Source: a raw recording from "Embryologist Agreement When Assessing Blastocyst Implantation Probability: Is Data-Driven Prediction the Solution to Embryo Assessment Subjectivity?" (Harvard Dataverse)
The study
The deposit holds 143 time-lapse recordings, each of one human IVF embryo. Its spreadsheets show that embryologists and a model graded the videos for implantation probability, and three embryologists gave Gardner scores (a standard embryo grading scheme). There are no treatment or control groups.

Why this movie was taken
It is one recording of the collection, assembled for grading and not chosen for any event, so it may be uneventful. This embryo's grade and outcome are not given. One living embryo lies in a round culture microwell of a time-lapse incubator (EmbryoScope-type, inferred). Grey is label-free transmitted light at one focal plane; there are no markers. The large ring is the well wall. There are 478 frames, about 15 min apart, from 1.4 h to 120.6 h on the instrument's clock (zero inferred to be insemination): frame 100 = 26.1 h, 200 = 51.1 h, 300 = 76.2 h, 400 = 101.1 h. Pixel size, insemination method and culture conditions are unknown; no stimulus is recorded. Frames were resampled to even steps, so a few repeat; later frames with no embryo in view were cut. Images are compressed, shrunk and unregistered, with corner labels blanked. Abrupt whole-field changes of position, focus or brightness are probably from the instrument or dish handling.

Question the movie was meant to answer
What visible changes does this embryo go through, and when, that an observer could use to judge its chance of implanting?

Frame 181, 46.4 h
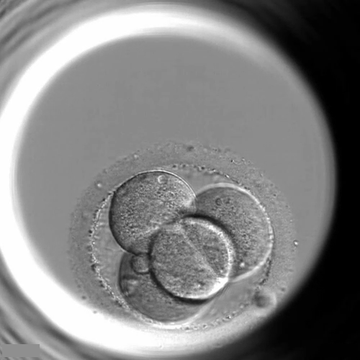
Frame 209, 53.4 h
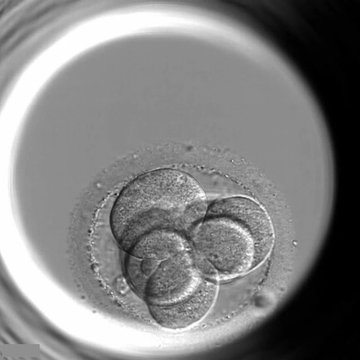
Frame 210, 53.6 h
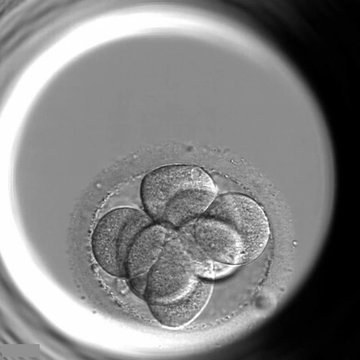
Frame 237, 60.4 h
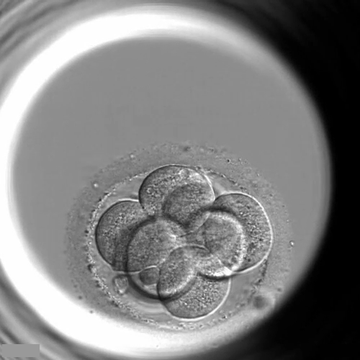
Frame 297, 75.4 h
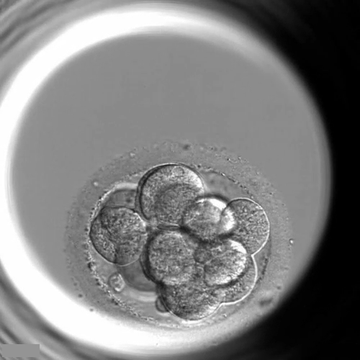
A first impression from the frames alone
The slowest four-cell blastomere produces two of the last cells to divide in the next round, and the lag widens. Seen: the lower and front cells divide first in the third round (51.6-53.1 h). The upper cell is last, and by 53.6 h its place is taken by an upper and a left daughter. In the fourth round the lower-right and lower-front cells again lead (71.4-72.1 h). The left cell splits only by 75.4 h and the upper cell by about 75.9 h. The spread grows from roughly 2 h to roughly 4.5 h. Established: cell cycles in human embryos drift apart after the eight-cell stage. Inference: the drift may be partly inherited within a clone rather than random per cell. A round inclusion retained by the upper cell serves as a natural lineage marker. Overlap makes the lineage provisional, the front-right cell was also late, and one embryo cannot exclude chance.

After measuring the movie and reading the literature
Slowest four-cell blastomere gives two late-dividing daughters
In one human embryo the last of four cells to divide produced two daughters that were again among the last to divide, but a cell from another family was just as late, so ordinary drift in timing is enough to account for it and inherited slowness is not shown.

What the claim most needs could not be done: all eight cells were not followed in depth, and none of three other movies could be scored. The findings below concern one embryo and seven of its eight cells.

The early lineage can be read for most cells. The upper two-cell blastomere divides at frame 149, the lower about a frame later. The upper and front cells are sisters, as are the lower and right. In the third round the lower cell divides at 202-203, the front at 208, the right at 209 and the upper at 210. The upper cell is last, as reported, but by one frame, which is the reading error. The upper and left cells seen at 210 are very probably its daughters: one large outline is replaced by two smaller ones, while the hidden lower-cell daughter remains a separate arc.

In the fourth round the order is lower-cell daughters (one hidden, probably 275; one 281), first front daughter 281-283, first right daughter 291, second front daughter 297, left 297, upper 298. The second right daughter is never seen to divide. So both daughters of the slowest cell are in the last three of seven. The third member of that group, the second front daughter, comes from another mother and has the longest cycle, 22.25 h, while its own sister's is about 18.25 h. Only one of three sister pairs is closely matched.

The spread widens from 2 h to 4.25 h over clearly seen divisions, or 5.75 h with the hidden one. Independent cycles with the real birth times put both late daughters in the last three of seven in 31% of runs (22-42% over a range of variability) and exceed a 2 h spread in at least 88%. Sister similarity is no better than chance (p = 0.43; 0.64 without the hidden cell). Against this reading, these two daughters match more closely than 79-94% of runs, and mother and daughter cycles rank together, though over four mothers (p = 0.083). The tests are weak and do not exclude inheritance.

The record does not discuss lineage; the paper was not available. The nearest paper opened traces human genealogies to 16 cells and reports unequal sister cycles and order becoming less fixed with each round. Another groups late third-round with late fourth-round cells using natural markers. This embryo adds an illustration.

Seen: late timing, widening, one matched and one mismatched pair. Inferred: the sisterhood and the hidden division. Untested: any cause. Inherited slowness is not supported.

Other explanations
1. Cycle length partly inherited within the four-cell clone. FOR: U1 and U2 match to 0.25 h; mother-daughter trend (p = 0.083); published late-with-late grouping (PMC7571684). AGAINST: F1 and F2 differ by about 4 h; no overall sister effect (p = 0.43; 0.64 without L2). About 25% that some of the lag here is inherited.
2. Inheritance from the two-cell stage. AGAINST: U and F come from the blastomere that divided first (by 1 frame, within error), and third-round order interleaves the halves (L, F, R, U). About 5%, within rival 1.
3. Wrong lineage or hidden-cell error: about 5% that upper and left are not sisters; about 25-30% that L2's apparent division is a displacement. R2 is open.
4. Imaging artefact: no repeats or field jumps. The single focal plane of overlapping cells hides R2 and most of L2, so it can alter the ranking and the 5.75 h figure. Resampling to 15 min can create or erase 1-frame differences, including U after R. Compression and shrinking cannot produce the 6 clear divisions or the 4.25 h spread; under 2% for those.
5. Aneuploidy or delayed genome activation in the late clone: untested, no markers.

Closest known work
NEAREST: PMC5081708 (Acta Naturae 2016; passages and the genealogy section opened): 15-min time-lapse of 101 human embryos, 68 without structural abnormality, genealogy traced to the 16-cell stage. Same: individual cycle lengths; sister cycles significantly unequal; cycle-duration differences between embryo types grow from third to fourth cycle; cell 2:2 often last at the four-cell stage, and its daughter 2:2:2 most often last (15th division) in 35-42% by embryo type. Differs: it stresses unequal sisters, and order becoming less fixed each round. The passages read do not give a sister-versus-cousin correlation.
PMC7571684 (PLoS One 2020; passages opened): refractile bodies as natural markers in human time-lapse. Same method idea and rounds; its clusters pair mean third-round order 1.69 with fourth-round 2.23, and 3.28 with 6.41. Late fourth-round cells seldom reach the inner mass. Differs: follows the marked cell line, not both daughters; the order includes birth time, so it is not itself proof of inherited cycle length (inference).
PMC11151110 (2024; passages opened): the larger two-cell blastomere divides first; it cites Junyent 2024 (not opened) that its progeny also tend to divide first later. Here the first-dividing half contains the slowest clone.
PMC9174281 (Sci Rep 2022; passages opened): asynchrony and outcome; in mouse, variation in second, third and fourth durations not significantly correlated.
LEFT AS NEW: only one more illustrated embryo, with one matched and one strongly mismatched sister pair.

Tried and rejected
Whole-field difference trace and phase-correlation drift check: marks division bursts but cannot assign cells. Close crops for hidden rear daughters: L2 probable, R2 not resolved. Scoring three other movies: lineages not recoverable. Sister permutation, jitter, independent-cycle models and mother-daughter permutation, repeated on the 7 scored cells, without L2 and over several SDs: no clear clone effect, low power. The earlier eight-cell figure (23% in last three) assumed an unseen cell; the seven-cell figure (31%) is the better match to what was scored. No automatic segmentation was tried because overlapping profiles lie in one focal plane.

